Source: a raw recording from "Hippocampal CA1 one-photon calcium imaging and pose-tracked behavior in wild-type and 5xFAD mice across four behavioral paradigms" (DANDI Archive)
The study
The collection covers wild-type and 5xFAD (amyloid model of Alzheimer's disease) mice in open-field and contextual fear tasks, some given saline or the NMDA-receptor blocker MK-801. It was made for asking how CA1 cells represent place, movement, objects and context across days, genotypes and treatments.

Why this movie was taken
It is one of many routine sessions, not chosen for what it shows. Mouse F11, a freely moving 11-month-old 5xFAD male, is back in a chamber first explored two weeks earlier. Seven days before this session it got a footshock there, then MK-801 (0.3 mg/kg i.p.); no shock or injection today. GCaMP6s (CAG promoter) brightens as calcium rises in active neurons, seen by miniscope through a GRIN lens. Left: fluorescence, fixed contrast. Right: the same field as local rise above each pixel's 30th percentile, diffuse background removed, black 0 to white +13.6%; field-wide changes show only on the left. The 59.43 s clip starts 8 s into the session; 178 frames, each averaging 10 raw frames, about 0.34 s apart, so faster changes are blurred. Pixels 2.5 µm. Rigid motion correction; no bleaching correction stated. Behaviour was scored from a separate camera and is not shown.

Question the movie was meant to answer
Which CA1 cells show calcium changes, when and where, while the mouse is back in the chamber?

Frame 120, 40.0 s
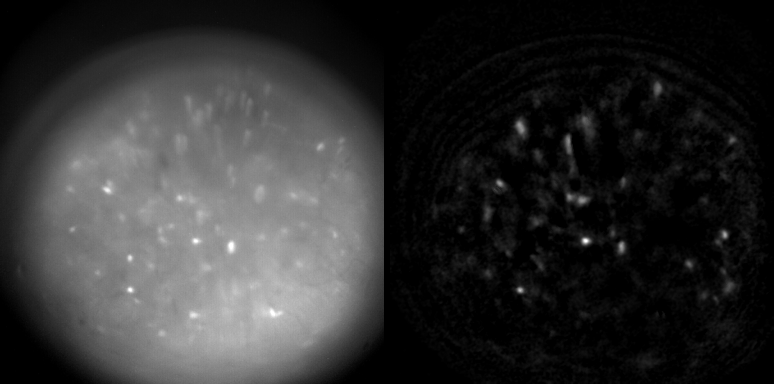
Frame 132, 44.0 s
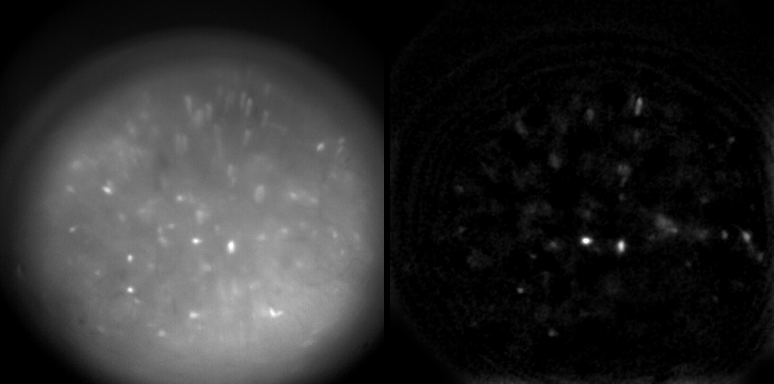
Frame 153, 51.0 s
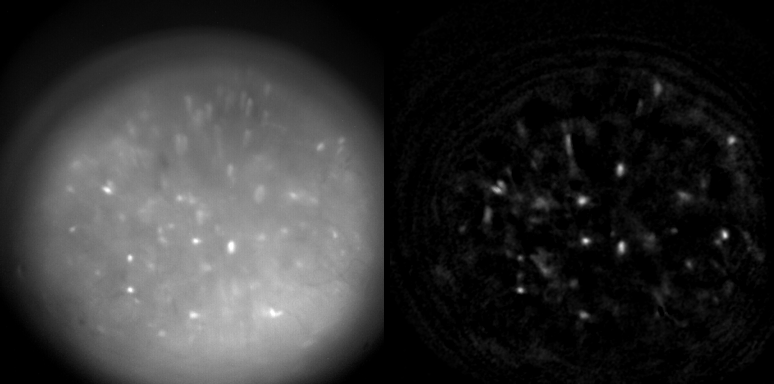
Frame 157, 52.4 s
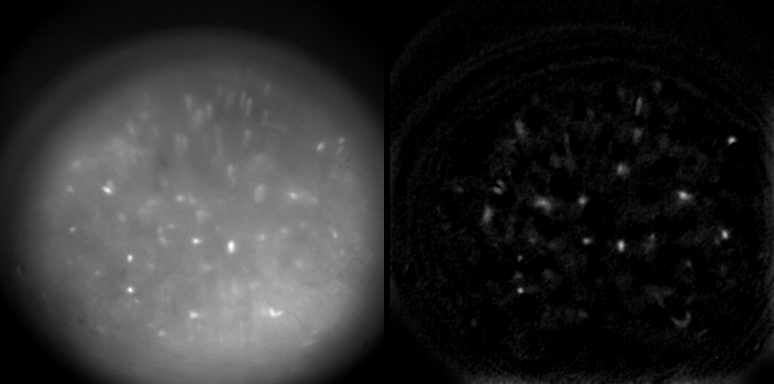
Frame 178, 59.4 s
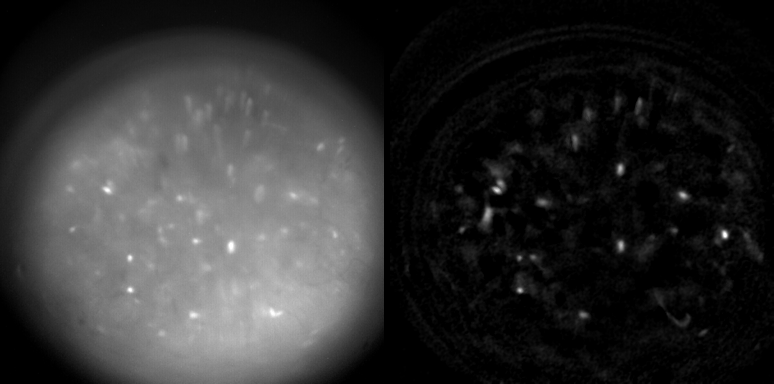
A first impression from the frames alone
A body appears inside the fan at 50.7 s and stays active to the end of the clip. Seen: a soft body emerges within the fan at 50.7-51.0 s, is distinct by 52.4 s, and is still above baseline in the same place at 54.1, 55.7, 57.4 and 59.4 s, long after the fan has faded. At 57.4 s the process from the leftmost soma points to it. It is not evident at 42.3 s, just after the first network event. Inference: it could be a separate neuron that became active with the leftmost soma and kept firing, a dendritic hot spot with prolonged calcium, or an astrocyte responding to local activity (CAG is not neuron-specific). Persistence for about 9 s exceeds ordinary GCaMP6s decay after one burst. Chance onset is possible, because other cells also became active around 51 s.

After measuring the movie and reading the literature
Separate spot near a dendrite fan stays bright
A roughly cell-sized spot lying over a neighbouring neuron's processes switched on at about 50.7 s and stayed bright for the last 9 s, but it did so after only one of that neighbour's seven detected bursts, so it is most likely another neuron that became active separately.

What limits this comes first: there is one body with one lasting onset, its cell type cannot be seen, and the full-rate recording and the rest of the session were not available.

The observation holds. A compact, roughly 24 by 17 µm spot brightens where the fan from the leftmost soma ends, strongly by frame 152 (50.7 s) and again at 52.0-52.7 s, and stays raised to the end. It is in raw fluorescence, shift is at most 0.04 pixel and no negative twin appears, so motion and background subtraction do not explain it. Averaging ten raw frames hides onset order below 0.34 s. One-photon projection can stack a separate cell on another cell's fan, which I think happened. The excerpt ends before the decay, so total duration is unknown. The place was not dark earlier, and weaker, displaced rises occurred nearby.

Whether it belongs to the leftmost neuron was tested by counting bursts. A lasting rise followed 1 of 3 bursts here and 0 of 4 in the same field two weeks earlier, where the same soma and fan are recognisable. That argues against an obligatory link, but the body's place was dimmer in the earlier session (1.5 against 7.5), so it may have been silent or out of focus there. Other measurements also go against separation: the onset trails the soma by 0.3-0.7 s, only 7.1% of frames fall that close after a burst, the earlier session shows a weak correlation (0.38), and dF/F at the body rises briefly with the late burst before falling below its plateau. At that burst the local contrast does not rise.

The moment was busy: 13 of 147 other sources rose with it, a 93rd-percentile window. Shared population drive is therefore as good a reason for the timing as the neighbour. The hold is not exceptional: 15% of 884 peaks here take at least 9 s to halve, and 4 of 5 other movies have step-and-hold sources, including a wild-type saline mouse. I claim no effect of genotype, drug or freezing; the body is high in 1 of 11 freezing bouts.

The best reading is a separate neuron (about 70%, inferred). The nearest opened paper, PMC11089000, shows astrocyte somata active for tens of seconds, but with slower onset; an astrocyte is not excluded. The source paper was not found and the record, as far as read, does not mention this. What is left as new is one unidentified body, not a phenomenon.

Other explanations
1. Astrocyte (~10%). For: CAG labels glia; PMC11089000 reports astrocyte somata active for tens of seconds at very high arousal. Against: most of the first step completes within two 0.34-s frames, whereas lags there are ~4 s from spikes and process-to-soma spread takes seconds; scored motion low. Not excluded.
2. Dendritic hot spot of the leftmost neuron (~8%). For: end of the process, starts just after the soma. Against: lasting rise in 1 of 7 bursts. A branch active only sometimes is not excluded.
3. Separate neuron recruited with or by the leftmost neuron (~10%). For: 0.3-0.7 s order, busy population moment. Against: 1 of 7 bursts, many cells rising.
4. Motion, focus, fan bleed-through or processing (~2%). Against: raw fluorescence step, shift <=0.04 px, no negative twin.
5. Freezing: the body is high in 1 of 11 tested freezing bouts (12.2 at 51.4-59.4 s; 6.5-8.7 in the other ten), so not a consistent correlate.

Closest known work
Nearest opened: PMC11089000 (passages). CA1 astrocyte somata can stay active for tens of seconds after high arousal. Same: long-held soma signal, GCaMP6s. Differs: identified astrocytes, two-photon, slow onset. Left as new: only one unidentified CA1 body with a sub-second onset, not a new phenomenon.
PMC12405281 (passages): one-photon CA1 imaging in 5xFAD during fear conditioning; network spike duration correlates with freezing. Differs: population measures, GCaMP6f.
PMC6608968 (passages): CA1 activity correlating with freezing. Differs: trace conditioning, groups of cells.
PMC6428725 (passages): localised dendritic calcium in CA1 interneurons during immobility; supports rival 2. Differs: two-photon, identified dendrites.
PMC12483510 (passages): prolonged somatic calcium in CA1 pyramidal cells; differs: head-fixed running.
PMC13400744 (not opened, search result): CA1 place cells in immobility.

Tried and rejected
Fan bleed-through as the source of the hold: rejected, as the strong late fan adds 0.0 local contrast, though dF/F there rises briefly. Drift or focus: rejected (shift <=0.04 px). Baseline or display: rejected, step in raw panel. Consistent coupling with the soma: 1 of 7 bursts. Freezing: 1 of 11 bouts. Derivative cross-correlation: no clear lag. My first draft judged decay from two transients (1.0-1.3 s) and treated the hold as implying continued firing; over 884 peaks the median is 2.4 s with 15% >=9 s, so I weakened that. Control: the step-and-hold detector finds this body, at the last frame it can test, and held sources elsewhere.

